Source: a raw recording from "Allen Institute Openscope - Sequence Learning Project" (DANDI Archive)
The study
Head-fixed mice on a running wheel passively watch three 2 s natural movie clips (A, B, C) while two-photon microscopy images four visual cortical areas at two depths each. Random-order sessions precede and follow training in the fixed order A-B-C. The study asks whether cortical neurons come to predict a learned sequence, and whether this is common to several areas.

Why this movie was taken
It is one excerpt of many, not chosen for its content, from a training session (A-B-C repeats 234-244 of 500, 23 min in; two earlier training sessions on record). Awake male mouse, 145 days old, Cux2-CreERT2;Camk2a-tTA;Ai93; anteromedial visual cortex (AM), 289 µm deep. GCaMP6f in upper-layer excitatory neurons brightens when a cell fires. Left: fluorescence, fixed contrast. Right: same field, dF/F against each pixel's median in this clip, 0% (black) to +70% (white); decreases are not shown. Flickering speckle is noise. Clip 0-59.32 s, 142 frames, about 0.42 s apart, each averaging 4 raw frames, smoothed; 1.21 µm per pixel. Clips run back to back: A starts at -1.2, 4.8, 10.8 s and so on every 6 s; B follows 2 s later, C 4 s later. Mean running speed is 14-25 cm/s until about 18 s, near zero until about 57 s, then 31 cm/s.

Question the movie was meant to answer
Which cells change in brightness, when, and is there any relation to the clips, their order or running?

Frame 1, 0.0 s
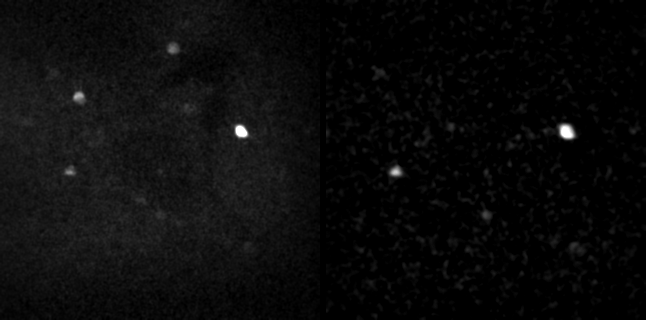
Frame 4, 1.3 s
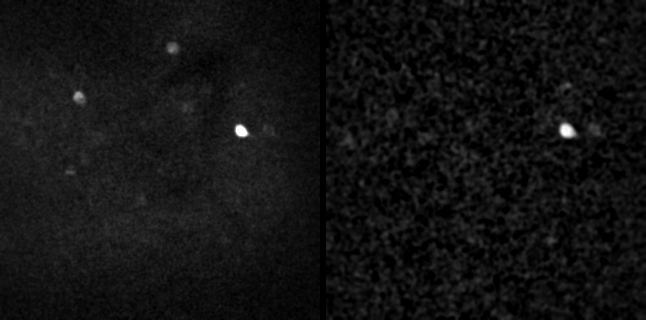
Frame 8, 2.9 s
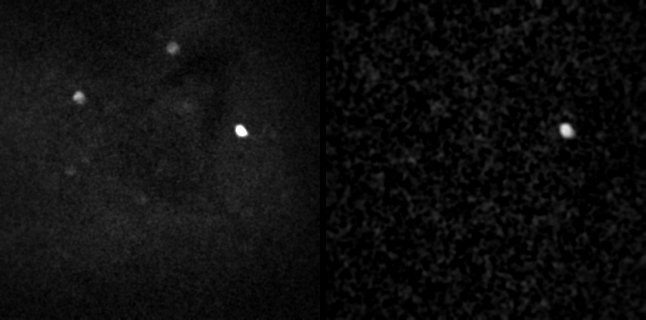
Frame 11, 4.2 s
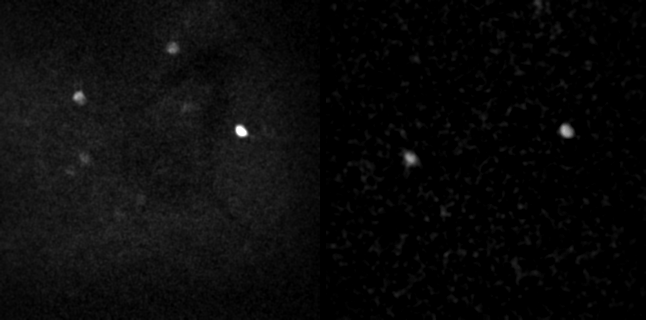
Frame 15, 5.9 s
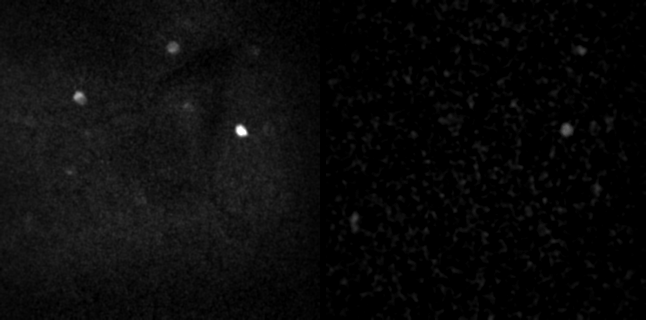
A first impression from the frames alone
The brightest neuron clears calcium unusually slowly, at the same rate in two separate episodes. Frames: the soma fades smoothly from 0 to about 10 s and again from about 28 to 39 s. The kymograph shows two similar tapers, and the notes measured a time constant of about 3.5 s both times, against 0.5-2 s in four other cells. The mouse ran during the first decline and was almost still in the second, and the dendrites were empty through both. Knowledge: GCaMP6f normally decays within several hundred milliseconds after spiking stops, although long bursts and saturated indicator prolong it. Inference: a cell-specific cause, such as indicator buffering, weak extrusion, prolonged store or mitochondrial release, or poor health, is likelier than tapering spikes, which would have to repeat the same profile. Deconvolution with one common decay constant would report false firing for many seconds in such a cell.

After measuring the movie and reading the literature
Neuron's cell body fades long after its dendrites
In one bright mouse visual-cortex neuron, the cell body stayed lit for seconds after its dendrites had gone dark in all four complete bursts seen over three days, but several neighbours fade as slowly, so the cell is not exceptional and the cause is untested.

First, what could not be done. Deciding between slow clearance and weak continued firing needs spike recording, and deciding on nuclear filling needs a z-stack; neither exists here. The tests that could be run of why this cell is slow came out negative.

When this neuron bursts, calcium signal fills the cell body and long dendrites (frames 58-64). The dendrites then go dark, while the soma fades for about ten seconds. In 4 of 4 complete bursts of this one cell, on three days, dendrites were at noise while the soma still held 9-27% of its peak; had they followed the soma they would have shown 44-117 units, and they showed -6 to -3. The fifth, partial decay at the clip's start is less clean, with 9.9 +- 3.2 units left. Continued firing is therefore unlikely, but sparse spikes that do not light the dendrites are not excluded.

The second episode decays with 2.9 s from the peak and 3.6-3.7 s later. 'The same rate in two episodes' is only compatible with the data: the first episode gives 2.8-5.2 s depending on pixels and starting frame.

'Unusually slow' is true only against the two neighbours fitted in this clip, at about 1 s. Over three clips of the same mouse, 5 of 8 cells exceed 2 s, including one dim cell. My first explanation, that bright cells after long bursts are slow, did not hold: decay time followed neither brightness, nor amplitude, nor rise time over 13 bursts in 9 cells. This is a small sample with one unfittable cell, so a modest effect could be missed.

Could processing make it? Averaging four raw frames blurs by 0.4 s, far less than the tail. Clipping would alter a whole-soma trace, so only unclipped pixels were used. Background shows no trend, and neighbours do not share the tail's timing, against focus drift or bleaching. Excerpting does matter: it cut off the first episode's onset, the end of the d141 decay, and any burst of the best comparison cells in this clip. Single-plane imaging could hide deeper dendrites.

What remains is slow somatic and fast dendritic clearance, seen; its cause, untested. It matches PMC6974354; slower decay after more spikes and in nucleus-filled cells is also in print. Deconvolving this trace with a 1.1 s kernel puts 34% of the inferred input in the tail, against 1% with 3.5 s; that warning too is anticipated. The dataset record is silent and no source paper was found.

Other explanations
1. Nuclear filling, over-expression or early ill health as main cause: 15%. For: no dark nucleus, core/rim 2.05-2.36; slow transients of nucleus-filled cells are published. Against: core and rim share one tau; bl170 has core/rim 2.49 but is fast; arbor intact. PSF blur limits this test.

2. Tapering somatic spiking: 10%. For: the re-rise at frame 5 and the dendrite residue of 9.9 +- 3.2 in episode 1; a 1.1 s kernel puts 34% of the input in the tail. Against: dendrites at noise in 4 of 4 complete bursts. Needed test, cell-attached recording, cannot be run; sparse spikes that fail to light dendrites remain possible.

3. Day- or state-dependent slowing: 5%. d145 at rest 3.1-3.7 s against 2.4-2.9 s on d140-141. One burst per condition, day and running confounded, episode 1 (running, d145) 2.8-5.2 s.

4. Artefact (clipping, focus, bleaching, averaging): 3%. See full report.

5. Store or mitochondrial release: 2%, not testable.

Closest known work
Nearest: PMC6974354 (opened at passages), layer 5 V1 cells with GCaMP6s: rise and decay slower in soma than in dendrites, attributed to compartmental buffering; nucleus-filled cells excluded. Same: slow soma, fast dendrite. Left as new: only a further example in upper-layer GCaMP6f cells, re-found over three days, with a multi-second tail.

PMC12045362 (opened at passages): GCaMP6f decay slows from 78 to 130 ms with ten spikes in boutons, two exponentials needed, linear inference gives false spikes in decays (shown chiefly for jGCaMP8f). Differs in compartment and timescale.

PMC9699699 (opened at passages): nucleus-filled GCaMP6m cells have wider transients and slower on/off rates. Differs: viral GCaMP6m, population means.

PMC8060029 (opened at passages): same genotype with cell-attached recording, but decay constants for 1-5 spikes only.

PMC12483510 (opened at passages): large prolonged CA1 transients; no decay analysis in the passages read.

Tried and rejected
Brightness or burst duration as cause: in my first draft, withdrawn after a check. First d141 dendrite mask: contaminated by another cell, replaced. Whole-soma and dF/F-panel traces: clipped. Radius-dependent tau from the peak, 3.2 s inside to 1.8 s outside: counts against a uniform cell if taken at face value, but outer rings include dendrites and neuropil, and late-tail annuli agree. Fill index as predictor: no consistent relation. Running effect: not separable from day. Expression gain: bright/L97 rises 1.02, 1.15, 1.58 but bright/top47 does not (2.68, 2.36, 2.35). 'Four other cells at 0.5-2 s': two fitted by hand; automated fits in this clip 0.45-1.5 s, apart from an ROI on the bright cell itself.

